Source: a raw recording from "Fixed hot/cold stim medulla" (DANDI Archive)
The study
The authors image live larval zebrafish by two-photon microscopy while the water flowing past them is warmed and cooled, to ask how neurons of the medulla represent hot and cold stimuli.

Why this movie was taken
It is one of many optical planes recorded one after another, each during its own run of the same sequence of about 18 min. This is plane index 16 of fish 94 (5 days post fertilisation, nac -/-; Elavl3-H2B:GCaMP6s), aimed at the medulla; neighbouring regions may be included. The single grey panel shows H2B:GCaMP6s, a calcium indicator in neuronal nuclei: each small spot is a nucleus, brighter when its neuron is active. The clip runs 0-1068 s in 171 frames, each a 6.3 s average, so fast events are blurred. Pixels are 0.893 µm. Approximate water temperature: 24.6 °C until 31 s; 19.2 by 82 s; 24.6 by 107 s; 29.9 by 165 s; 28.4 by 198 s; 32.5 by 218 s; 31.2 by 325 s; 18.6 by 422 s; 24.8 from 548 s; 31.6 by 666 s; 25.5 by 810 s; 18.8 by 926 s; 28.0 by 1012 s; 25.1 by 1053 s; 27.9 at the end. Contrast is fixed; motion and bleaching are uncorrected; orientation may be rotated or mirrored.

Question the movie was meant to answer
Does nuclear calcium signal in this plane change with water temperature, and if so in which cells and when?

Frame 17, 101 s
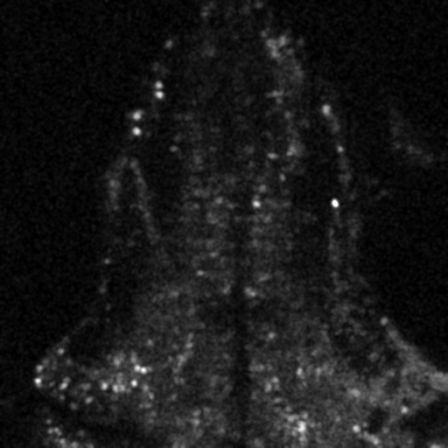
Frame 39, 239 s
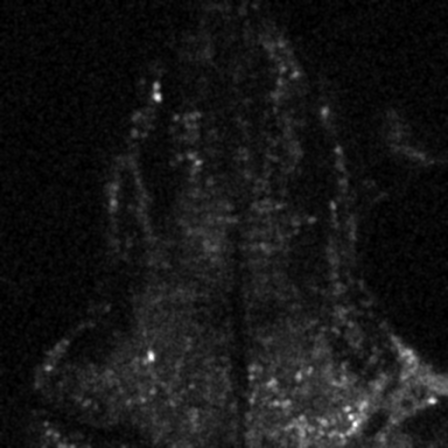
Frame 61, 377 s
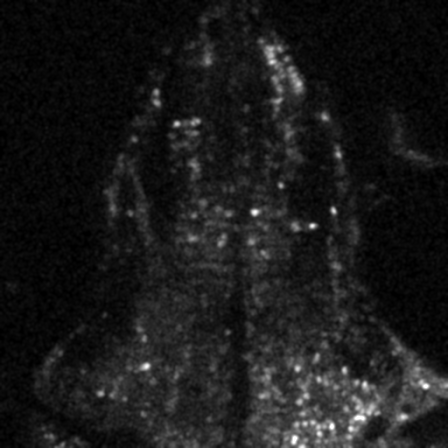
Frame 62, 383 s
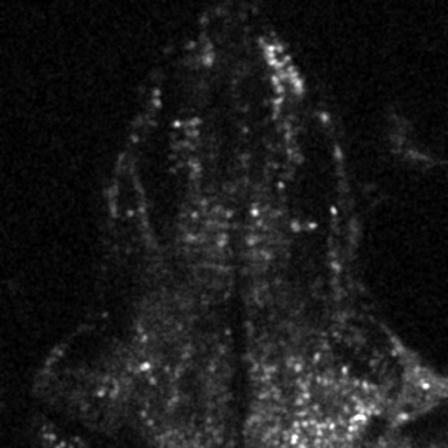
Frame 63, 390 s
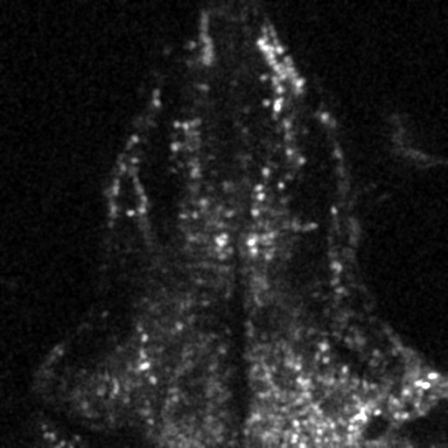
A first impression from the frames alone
A lateral-chain file stands out after each of the three cold periods: a possible cold-offset or warming-from-cold group. Seen: these nuclei are among the brightest cells left at 101-151 s, 534-578 s and 993-1005 s, while the cold-recruited ensemble goes dark. They are weak at the cooling peaks (63 and 396 s) and faint in heat (182, 666 s). Three repeats at the end of three cold periods have the opposite sign to the population. The notes mention them piecemeal but never propose one group. Inference: they could be released from inhibition when cold drive ends, or signal warming from cold, mirroring the pair that rises when heat is withdrawn. Rivals: the tissue slides caudally at each rewarming, which could bring this file into focus each time. The file is also bright at 31 s without any rewarming, and part of it is already bright at 974 s.

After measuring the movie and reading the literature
Cool-active hindbrain cells outlast the cold response
In a row of four hindbrain nuclei that seems to light up after each cold spell, two are already bright at room temperature before any cooling and go dark in heat, so they stand out after cold because their neighbours stop first.

Axial position, the control this claim most needs, was not measured: there is one optical plane and no calcium-insensitive marker. Everything below is limited by that.

The first reader saw a row of about four nuclei in the left lateral chain stay bright as the cold-recruited cells go dark. That is there in the named frames. Calling it a cold-offset group is not supported: 3 of 4 nuclei share the population's cool-active sign, and none of the four passes a test for rising at all three rewarmings with silence in heat.

Nuclei C and D are the clear case. At 24.6 °C, before any cooling in the run, D is already bright and C becomes so within seconds. D peaks in cold, and both fall to about 0.1 in heat. They stand out after cold because the fork ensemble is off by about 22-23 °C, whereas D first falls near 28 °C in 2 of 3 warmings; in the other it flickers off at constant 24.9 °C. A is a weaker, uncertain relative. B behaves differently, rising in 3 of 3 rewarmings (p = 0.13) but also bright in steady heat and dropping at constant temperature, so focus is its likeliest cause.

Tissue motion is large, with about 12 px of sliding in the upper field and poor registration in fast heating. D survives the checks that could be run: at matched displacement it is four to six times brighter in cool than in heat, and from 842 to 942 s it climbs from 0.07 to 0.54 at nearly constant position. C is partly position-limited, and A shows no difference in one band. The 6.3 s averaging hides fast events but cannot create minute-long states; clipping touches D in 4 of 171 frames; the whole run was used, so excerpting is not a cause.

A possible memory of past heat remains: near 25 °C D is off in 2 of 2 approaches from heat but on at baseline and after cold. The image state differs between those histories, matching it shrinks the gap (0.29 versus 0.09), and the four movies other than plane 18 do not show the pattern above chance.

Cells that do rise at each rewarming and are low in heat exceed a lenient chance level in 3 of 5 other movies. That favours the reader's general idea elsewhere, not in this file.

The record has no paper or figures. Cool cells active at rest and suppressed by warming are known in mouse skin (PMC7272120). Any link to such input is untested. A volumetric recording with a static marker and repeated 25 °C holds from both sides would decide.

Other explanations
1. Cold-offset or warming-from-cold group (first reader). For: visible after 3 of 3 cold periods; B rises in 3 of 3. Also for the general idea: cells that rise at all three rewarmings and are low in heat exceed chance in plane 9 (16/390, chance 3.7), fish 72 (13/324, 4.1) and fish 95 (12/393, 5.9), so such cells may exist elsewhere. Against: 0 of 4 nuclei here pass that test (main 3/281, chance 3.9, p = 0.76); 3 of 4 do not rise on average. About 5% for the file, 15% for B.

2. Axial motion. For: displacement follows warming; registration collapses in fast heating; frame 1 looks like post-cold frames; B falls from 0.44 to under 0.1 within 12-18 s at constant 24.6 °C; C is dim at extreme y. Against for D: checks above. About 55% as the main cause of B, 15% as the whole account of D.

3. History-dependent cool cells. For: at 24-25.3 °C D is 0.42 after cold and 0.55 at baseline, 0.09 after heat, with a second post-heat approach (358-383 s) also 0.11; C 0.24, 0.37, 0.06, 0.06. Five of 281 main cells and 3 of 272 in plane 18 show the full pattern (chance 0.9 and 0.4). Against: post-heat and post-cold image states differ (r 0.66 across, 0.84 and 0.79 within; y -5.3 versus +0.2); picking the most similar post-cold frame shrinks D's gap to 0.29 versus 0.09; 0-1 cells pass in each of the other four movies; 61 main cells lean this way and 56 the other. About 15%.

4. Water probe leading tissue temperature: could shift thresholds, but would need a lag longer than the 62 s hold near 25 °C after heat. Under 10%; no tissue temperature is recorded.

5. Clipping or bleaching: over 10% of pixels clipped in D in 4 of 171 frames, A and C in 1 each, B in 0; D returns to high level late in the run. Unlikely.

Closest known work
Nearest, PMC7272120 (opened, passages), The Sensory Coding of Warm Perception. Same: cool-sensitive cells active at rest (27 °C), more active on cooling, suppressed by warming. Different: spikes in mouse skin C-fibres, which adapt to background temperature. Left as new: only that two nuclei in larval zebrafish medulla show this profile and outlast their neighbours.

PMC9946826 (opened, passages), The cellular coding of temperature in the mammalian cortex. Same: cool responses of differing duration (transient and sustained). Different: mouse cortex and brief stimuli; no after-heat state in the passages read.

PMC8374708 (abstract only): cutaneous stimuli in lamina I projection neurons.

PMC7318612 (abstract only): correction of axial motion with an anatomical reference channel, the control missing here.

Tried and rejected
- First registration attempt failed on an unsupported argument; replaced by own FFT registration.
- Similarity to plane 18 and ganglion brightness as depth gauges: both mix activity with depth; not used.
- Matching post-heat to post-cold frames by the masked surrounding image: best matches reach only r about 0.71, so histories cannot be compared in the same image state.
- Plane-9 copy of D: chosen by brightness after cold, hence biased, and its trace is lower in cold at 57-75 s and 396-415 s (0.29, 0.20) than after cold, unlike D.
- The chance model shifts cells independently and so ignores shared temperature and motion signals; its p values are too small, and counts above chance are leads only.

